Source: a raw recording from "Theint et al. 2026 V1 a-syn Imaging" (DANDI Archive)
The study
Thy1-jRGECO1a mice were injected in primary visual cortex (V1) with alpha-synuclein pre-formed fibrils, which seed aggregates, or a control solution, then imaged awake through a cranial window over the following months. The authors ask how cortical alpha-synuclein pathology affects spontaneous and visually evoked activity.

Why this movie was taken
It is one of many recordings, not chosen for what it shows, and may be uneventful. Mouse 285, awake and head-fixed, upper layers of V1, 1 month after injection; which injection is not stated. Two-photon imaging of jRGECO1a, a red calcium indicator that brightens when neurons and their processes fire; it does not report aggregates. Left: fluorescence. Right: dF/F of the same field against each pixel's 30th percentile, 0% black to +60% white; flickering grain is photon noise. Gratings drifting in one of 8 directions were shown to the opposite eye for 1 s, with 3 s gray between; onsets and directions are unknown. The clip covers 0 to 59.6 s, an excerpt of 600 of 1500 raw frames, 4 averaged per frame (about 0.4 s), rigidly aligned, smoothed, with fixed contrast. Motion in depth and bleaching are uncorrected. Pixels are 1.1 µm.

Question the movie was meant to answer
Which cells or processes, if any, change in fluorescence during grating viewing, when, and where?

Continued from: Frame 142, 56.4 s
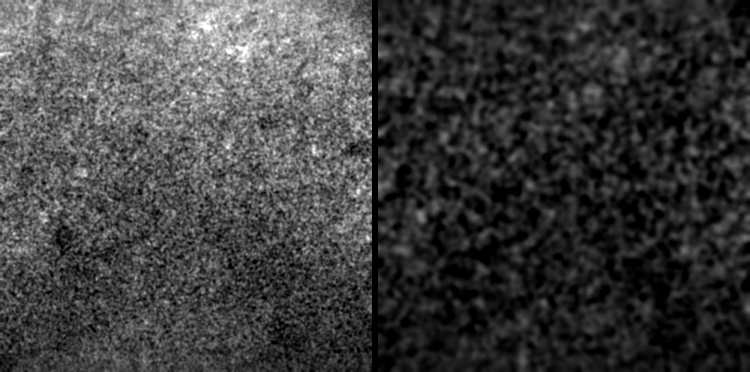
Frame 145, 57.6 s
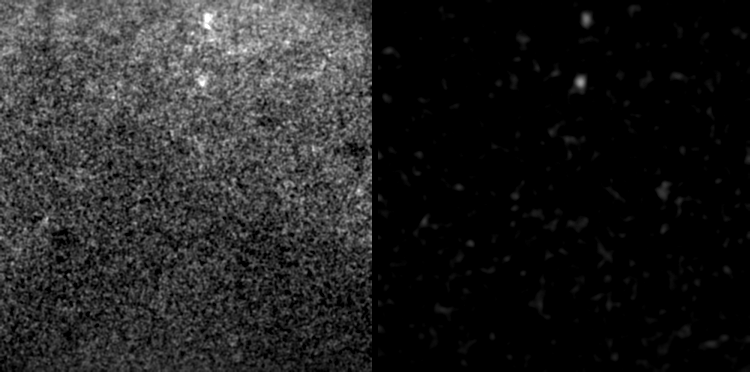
Several cells fire in turn during a modest field-wide elevation that lasts from 56.4 through 57.2 s and is gone by 57.6 s. It spans about 1 s and begins on the 4 s series, so a grating response is plausible. Its fall in one step is within the clearance time of jRGECO1a in Thy1 lines, though a brightness change could add to it.

At 56.8 s many compact sources stand out, including the ring-shaped soma seen at 56.0 s, now raised by about 40%, and a cell at the far edge of the dim tissue that stays high through 57.2 s. At 57.2 s the three cells that fired together at 1.2, 12.8 and 24.8 s are raised together again, two of them weakly. This fourth joint appearance again falls early in the 4 s cycle, which strengthens the case that they share a visually driven input.

At 57.6 s two other cells, about 70 µm apart in the best-lit tissue, are strongly raised while their surroundings are low. Other cells keep their contrast in proportion to the field, so new firing is more likely than a new plane.

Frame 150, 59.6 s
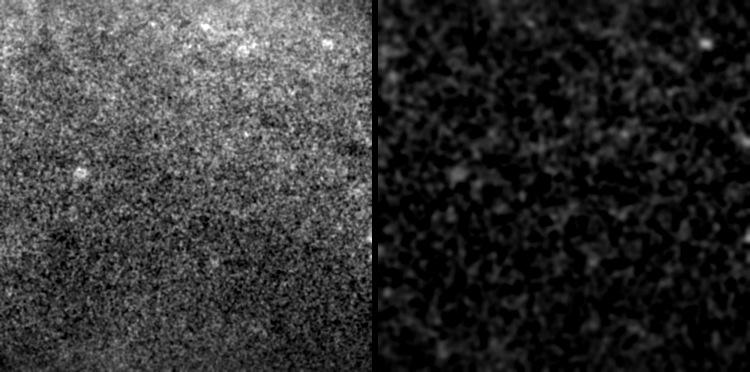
Cortical activity stays sparse to the end: average dF/F recovers weakly and unevenly from 58.0 s and is about 4% at 59.6 s. This climb begins off the 4 s series counted from 0.4 s, so it adds no support for grating locking.

Of the two sources from 57.6 s, one is lost by 58.0 s and the other is only weakly raised, as expected when calcium clears after short bursts. A small soma near the side of the field shows a complete transient: it is faintly raised at 58.0 s, up by nearly 50% at 58.4 s, weak at 58.8 s and lost by 59.2 s. That rise and graded fall in one place, without a matching swing in its surroundings, fits a brief burst, and the same cell was raised from 21.6 to 22.8 s.

The soma that is bright at rest, in the tissue opposite, is clear at 59.6 s with only weak dF/F. A new source in the best-lit tissue at 59.6 s cannot be tested, because the clip ends.

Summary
V1 turns visual input into sparse spiking, which opens calcium channels; the calcium brightens jRGECO1a in pyramidal neurons and, more diffusely, in neuropil. Here roughly a hundred compact sites, many of them ring-shaped somata, brightened for one to a few frames each. Rises far outnumbered equally large dips, and most recurred at the same sites, as expected of calcium transients. Clear examples are 4.4–4.8, 12.4–13.6, 14.4, 19.2, 26.4, 36.4, 50.8–51.2 and 58.4 s. The field-wide signal swung every second or so, with high points at 0.4, 24.4, 32.4 and 50.4 s and low points at 30.8, 38.8 and 57.6 s. The same cells and dark vessel-like patches are present in the brightest and dimmest frames, and cell contrast rises and falls in proportion to the field, so depth motion is not the main cause. Fast one-frame drops do not exclude calcium either: in other Thy1-jRGECO1a lines the signal halves in 110–180 ms [PMC6181368]. Changes in overall brightness or small movements may still contribute.

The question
The movie supports a grating response, within limits. Averaged over 15 cycles of 4 s, the field-wide signal peaks about 0.4 s into the cycle counted from 0.0 s, some 4% above its mean, and returns to the mean by about 1.2 s; 4 s is its strongest period, although single cycles are variable. The rise is larger where resting fluorescence is higher and includes cell bodies, so screen light leaking in is unlikely. The 4 s rhythm also appears in three other grating recordings from this study and is absent from two black-screen recordings of this mouse. Neuropil responses to gratings that are more reliable than somatic ones are known in V1 [PMC5519560]. About a quarter of the active sites are also locked to the cycle, against one in twenty expected by chance. The clearest are three cells 100–165 µm apart that fire together at 0.8–1.2, 12.4–13.6, 24.8 and 57.2 s, and a soma beside a vessel-like patch in the dimmer tissue at 4.4, 12.4, 24.4 and 36.4 s, plus once off-cycle at 50.4 s. Most other events, including the large ones at 14.4, 26.4 and 50.8 s, are not tied to the cycle and are probably spontaneous. Onsets and directions are not given, so latency and tuning cannot be measured. Nothing here bears on alpha-synuclein.

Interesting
1. Three separated cells return together four times, always early in the cycle. They may share a preferred direction or orientation, or common input. I am fairly confident that they co-activate, less so of the reason. Aligning the full recording to the stimulus log would show whether the same grating precedes each episode.

2. Only about a tenth of the variance of the field-wide swings is at the 4 s rhythm. The rest could be arousal-related neuropil activity, small movements, or fluctuation in illumination or detection. Recording running and pupil size, with a calcium-insensitive second colour, would separate these.

3. One soma in the dimmer tissue stays about 30% brighter than its surroundings and is detectable above them in every frame, mostly with little dF/F. It could hold much sensor, raised resting calcium, or sensor trapped in lysosomes, as reported for jRGECO1a [PMC4846379, PMC6181368]. I am confident that it stays bright, but not why. A calcium-insensitive marker, lifetime imaging and later lysosomal staining would distinguish these.

